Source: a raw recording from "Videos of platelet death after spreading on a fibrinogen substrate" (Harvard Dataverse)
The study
The depositors filmed blood platelets on a 100 µg/ml fibrinogen substrate by epifluorescence; the deposit's subject is platelet death after spreading. There are three distinct videos and no designated control. Not every platelet shown necessarily dies.

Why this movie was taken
No specific reason is recorded. It is a brief view of a later field (3 of 5) from one video that moves between fields: 33 frames, source frames 234-266 of 302. The earlier history of these platelets is not shown, and fields from one video are not independent experiments. Single grey channel; the label is not recorded, though bright outlines suggest a membrane or surface label (inferred). Brightness is not a known readout of calcium or viability. Species, any agonist, whether flow was applied, frame interval and time since adhesion are unknown. About 0.096 µm per pixel, field 46 x 34 µm. The images are the green component of a lossy pseudocoloured AVI, with 4x4 pixel averaging, one fixed linear contrast, and no registration or bleach correction. The brightest areas may be saturated; whole-field blur, shifts or brightness changes are likely instrumental.

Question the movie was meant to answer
What, if anything, changes in the shape, outline and fluorescence distribution of individual platelets on fibrinogen during this short view?

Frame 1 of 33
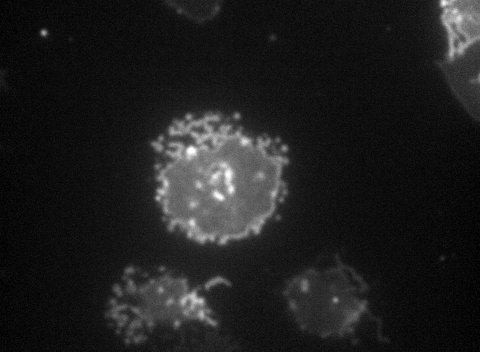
These are blood platelets, anucleate cells that attach to fibrinogen mainly through the integrin αIIbβ3. In other work, integrin engagement signals through Src-family kinases and Syk to drive actin assembly, flattening the cell against the surface, while myosin pulls inward. The extra membrane for spreading comes partly from the open canalicular system, a network of surface-connected channels. Some adherent platelets later die: sustained calcium entry and mitochondrial failure break down the cytoskeleton, and the membrane blebs and sheds vesicles. This view asks whether individual outlines and membrane distribution change over a short interval.

The platelets are already well past attachment. The central one has spread to roughly 12 µm with its fringe and keeps a continuous, rounded body, but beads and short tubules crowd its margin, most densely along one side. That membrane was probably left behind as the edge retracted, or is vesiculating; one frame cannot separate these. Bright curved structures near its centre may be canalicular or internalised membrane. The lower-left neighbour is more fragmented, with a small body between clusters of beads and tubules, whereas the lower-right one is compact and trails thin, wavy tethers. These differences suggest different stages of remodelling, but do not show which cells are dead.

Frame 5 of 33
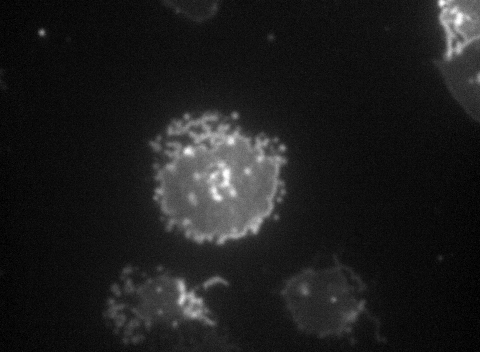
The central platelet is rearranging membrane inside a stable footprint. Its rounded outline and fringe of beads and tubules keep nearly the same layout, while the bright structures within the body shift: the central loop changes shape from frame to frame, and nearby spots move back and forth or blur. The interior structures are therefore mobile, whereas the fringe appears anchored, presumably to fibrinogen. This fits membrane left behind by earlier retraction better than beads now being shed, although slow vesiculation remains possible. Mobile endosomes or canalicular membrane could explain the internal movement; it may be passive jostling or cytoskeleton-driven, and focus changes may add to it.

The lower-left platelet gathers a bright strip where its body meets the tubule cluster, starting at frame 4 and lengthening by frame 5. The strip's brightness relative to the neighbouring body roughly doubles from frame 1 to frame 5, so this is local to the junction. The outer edge there stays put to within about 0.1 µm once the field's small shift is allowed for, so no retraction is shown; membrane is probably folding or piling up at a fixed margin, or a tubule has come into focus. The curved fragment beside it stays put. None of this distinguishes living from dying cells.

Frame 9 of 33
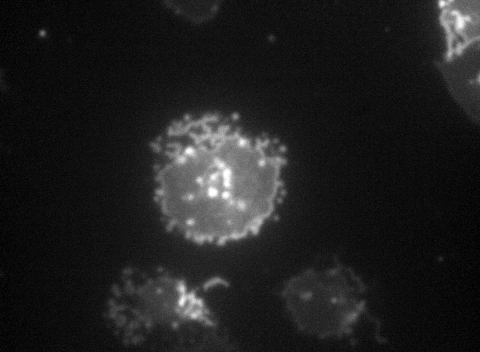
The central platelet keeps remodelling its internal membrane while its edge holds still. The lower part of the central loop resolves into two compact, bright bodies by frame 8, still distinct at frame 9, while one limb persists as a short rod. Probably tubular canalicular or endosomal membrane is rounding up or breaking into vesicles, though clustered vesicles shifting in depth could look the same. A spot on the right side of the body shifts outward between frames 6 and 7, and a spot sits against the upper-right margin from frame 8. It has probably moved about 1.4 µm to the edge, although a marginal spot lay near there at frames 4 and 5 and may simply have come back into focus. Other spots appear below the cluster and cannot be tracked reliably, so fusion is not shown.

The fringe beads keep their places, which further supports anchored membrane rather than active shedding. The lower-left platelet retains its bright strip, without further gain relative to its body and without retraction, so the earlier folding was brief or has paused. In the lower-right platelet, one internal spot shifts and changes shape while its neighbour stays put, so interior mobility is not unique to the central cell.

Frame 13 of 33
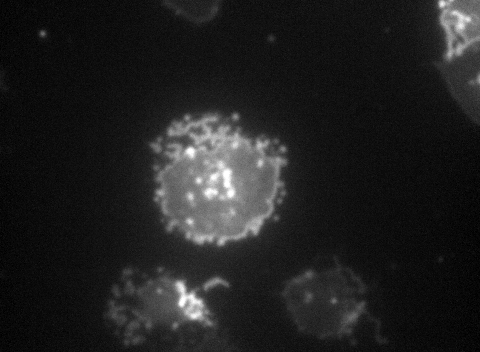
The central platelet's internal membrane keeps changing its connections while the cell stays spread. The rod lengthens into the position of the right-hand compact body at frame 10, the two look separate at frame 11, and they are touching again by frame 13. The left-hand body breaks into smaller lumps by frame 12. The separation noted earlier was therefore not a lasting break-up. A flexible, beaded tubule or a cluster of jostling vesicles, moving partly in depth, would explain this better than one-way vesiculation. The spot at the upper-right margin holds its place throughout, so some membrane is held near the edge.

At frames 10 and 11 a faint thread runs from below the cluster toward the lower margin, then is lost. It could be a canalicular tubule briefly in focus, but a surface connection is not shown.

The fringe stays anchored. The lower-right platelet brightens at one site on its upper margin from frame 10 to frame 13, where a patch had also flickered at frames 4 and 8. Membrane therefore returns to that site, as a local fold or a visiting vesicle, with no clear retraction. The lower-left outline holds. No platelet shows collapse or new ballooning.

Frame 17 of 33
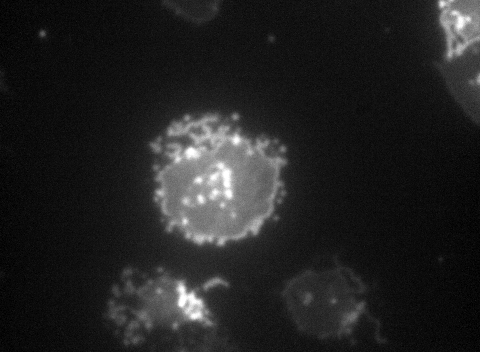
The central platelet's internal membrane is loosening in one part and holding together in another. The arch and its right-hand rod keep their shape and place, while the left-hand body splits by frame 14 into two spots. These line up as an oblique rod at frame 16, then separate again by frame 17. This reversible joining supports a flexible, beaded tubule or loosely tethered vesicles over permanent fragmentation. The rod's lower end likewise looks partly detached and then continuous again.

The spot that had rested at the upper-right margin sets off at frame 14. It slides about 1.5 µm along the inside of that margin by frame 17, dimming as it goes, so it is probably a vesicle or tubule tip moving partly in depth. Another spot on the right appears faintly at frame 14, elongates at frame 15 and is gone by frame 16, probably crossing the focal plane. Spots look brighter where the body meets the dense fringe, but that side of the whole field is brightening across several cells, so local gathering is not shown.

The lower-right platelet loses its marginal patch after frame 15, which favours a transient fold or visiting vesicle over lasting edge remodelling. The lower-left platelet's body, beads and cluster brighten together without retraction, as does the facing side of the central cell. This probably reflects changing illumination more than new membrane.

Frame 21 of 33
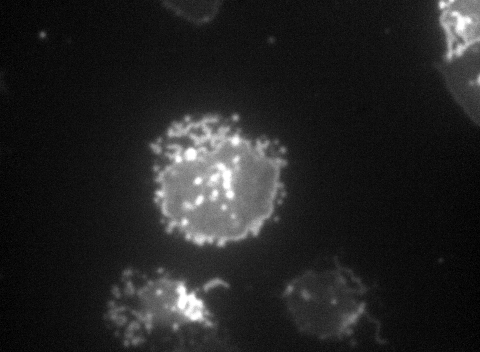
The central platelet keeps moving membrane inside a fixed footprint, and one spot can now be followed over several frames. It is the spot that left the upper-right margin: it sharpens at frame 18, lies about 0.7 µm farther inward beside the arch by frame 20, then stays there, gaining a faint tail by frame 21. From its resting place at the margin it has travelled a little over 2 µm. This is probably a vesicle or tubule tip carried along and away from the cell edge. The dim frames on the way leave room for a second object, and its origin from the surface is not shown, so endocytosis cannot be claimed.

In the left-hand group, the two lowest spots draw together by frame 19, blur, and form an oblique, beaded line by frame 21. This repeated joining again favours tethered vesicles or a flexible tubule. The arch and rod hold their shape, so mobility differs between neighbouring structures.

The lower-right platelet shows a bright patch at its upper-left corner at frame 21, about 2.4 µm along the margin from the site that brightened earlier. A vesicle arriving at the edge or a new local fold would explain it; it is not a return to the same site. The fringe, lower-left strip and cell outlines hold, with no sign of collapse.

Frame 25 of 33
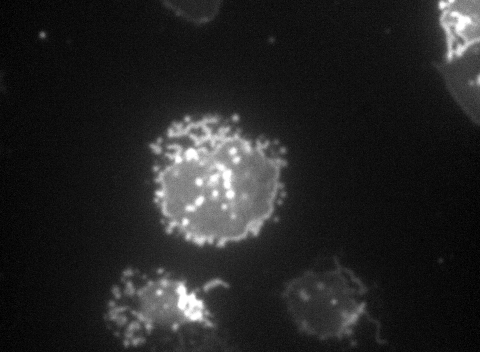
The central platelet carries a bright piece of membrane inward from its edge. The spot where the upper margin meets the fringe dims at frame 23 and shifts slightly inward, then lies about 1 µm inside by frame 25, beside the stationary spot that came from the upper-right margin. This is probably a vesicle or tubule tip moving along the cytoskeleton. Two spots have now moved away from the edge, although uptake from the surface is still not shown.

In the lower-left part of the body, the oblique line separates into two spots by frame 22 and rejoins at frame 24, again fitting a tether or flexible tubule. A faint tail off the rod's lower end at frame 24 does not last.

In the lower-right platelet the marginal patch seems to travel. It leaves the upper-left corner, lies against the internal spot at frame 22, appears at the upper margin at frame 23, stretches inward at frame 24 and is about 1 µm inside by frame 25. Steps of 1-1.5 µm per frame make its identity probable at best, but they favour a mobile vesicle over a fold. The arch, fringe and outlines hold, so traffic continues without collapse or blebbing.

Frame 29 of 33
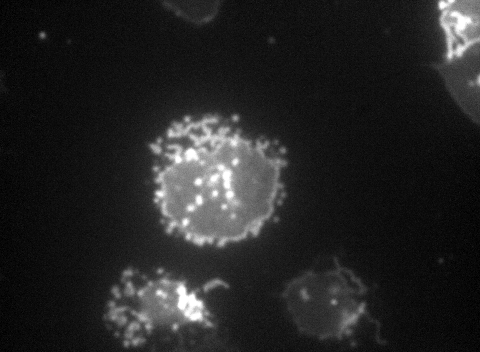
The central platelet moves its internal membrane back and forth rather than steadily inward. The spot that had travelled in from the upper margin reverses at frame 26 and is back beside the fringe by frames 28-29, roughly 1 µm away, while its neighbour barely moves. This weakens my earlier suggestion of inward transport: a tethered vesicle, a flexible tubule tip or short two-way cytoskeletal movement would fit better, and uptake remains unproven.

The lower-left pair inside the body opens a gap at frame 27, draws closer at frame 28 and parts again by frame 29, as before. The arch and rod stay put.

In the lower-left platelet, one internal spot becomes a close pair from frame 27, either a vesicle dividing or a second one arriving. The lower-right platelet's deeper spot cannot be followed reliably. At frame 29 the dim upper-right platelet shows a faint thread from its pointed corner, possibly a filopodium or retraction fibre. The main outlines and fringe hold, without blebbing or collapse.

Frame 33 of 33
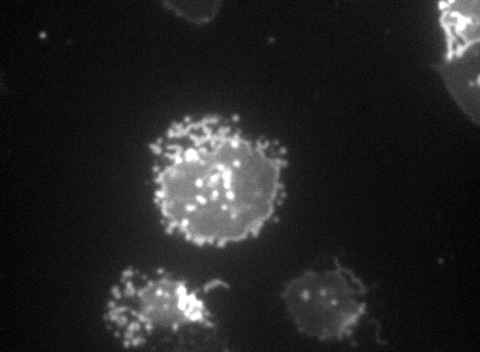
The platelets end this view still moving internal membrane inside stable outlines. In the lower-right platelet, a spot near the upper right of the body moves steadily toward the left side, covering about 2 µm between frames 30 and 33 in similar steps, while the elongated structure ahead of it rounds up by frame 31. These are probably a mobile vesicle and a tubule shortening or turning end-on. The even, one-way path is more suggestive of transport than the back-and-forth seen in the central cell, but four positions cannot exclude drifting or movement in depth.

In the central platelet, membrane brightens against the left margin at frame 31, appears as a separate hazy spot inside it at frame 32, and is gone from there by frame 33. This was probably a vesicle crossing the focal plane; a brief edge fold is less likely. The left-hand pair reorients while the arch and rod hold, again suggesting tethering. The spot that returned to the upper margin stays there.

The lower-left pair persists, slightly farther apart, without resolving division from arrival. The anchored fringes and absence of new blebbing or collapse mean this view documents membrane mobility, not death.

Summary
Platelets spread on fibrinogen by coupling integrin adhesion to actin assembly, drawing surface from canalicular membrane; this background comes from other work. Here they arrive already spread, and membrane moves inside nearly fixed footprints. In the central platelet, a central loop changes shape over frames 1-8 and resolves into an arch, a rod and compact bodies. These join and separate through frames 10-17, while the arch and rod settle. One spot rests at the upper-right margin over frames 8-13, slides along it and comes to lie beside the arch by frame 20, a little over 2 µm away, where it stays. Another leaves the upper margin at frames 23-25 and returns by frames 28-29, so movement can be lasting or reversible. From frame 17, most other internal spots hold their places to frame 33, although the left-hand pair keeps joining and parting. The lower-left platelet gathers a bright strip beside its tubule cluster at frames 4-5, which persists. In the lower-right platelet, membrane visits several sites on the margin, and one spot crosses about 2 µm of the body in frames 30-33. Beaded fringes and trailing tethers stay anchored. Real durations are unknown.

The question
This movie answers the question partly. Outlines change little: the central platelet and its fringe keep their layout in frames 1, 9, 17, 25 and 33, and the lower-left margin stays put once the field's shift at frames 4-5 is allowed for. Label distribution does change within individual platelets. The central loop resolves into separate structures (frames 1-9), marginal spots move inward (frames 13-20) or in and back (frames 23-29), and the lower-left junction brightens relative to its own body (frames 1-5). The later brightening is different. The lower-left body and its separate beads rise nearly threefold from about frame 7, the near side of the central cell about twofold, and its far side hardly at all. This smooth gradient crosses cell boundaries, so it probably comes from uneven illumination and is no evidence of membrane gain. Spot movements cannot be explained that way, but depth changes could contribute. The movie does not show whether any platelet is dying, how the fringes formed, or how fast anything moves.

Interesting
First, the central platelet's internal membrane seems to settle: spots present at frame 17 mostly remain at frames 25 and 33, whereas the frame 1 pattern is lost by frame 9. The fringe keeps its pattern in both periods, so steadier focus alone is unlikely to explain the difference; membrane may have become tethered. I am moderately sure of the pattern and unsure of the cause. Calibrated confocal tracking, with and without actin or microtubule inhibitors, would test this.

Second, joined spots repeatedly separate and rejoin, suggesting a flexible tubule or tethered vesicles, while a few others travel 1-2 µm. I am moderately sure. Super-resolution or correlative electron microscopy could show a connection, and a cell-impermeant surface quencher would tell open canalicular membrane from sealed vesicles.

Third, the lower-left platelet forms its bright strip within about two frames, at a margin that does not retract, and the strip then keeps pace with the rest of the cell. Sudden local folding is plausible, but I am unsure, since a tubule entering focus would look similar and the strip later saturates. Volumetric imaging with actin, myosin and integrin labels, plus myosin inhibition and a flat-field reference, would test it; calcium and annexin V reporters would test any link to death.

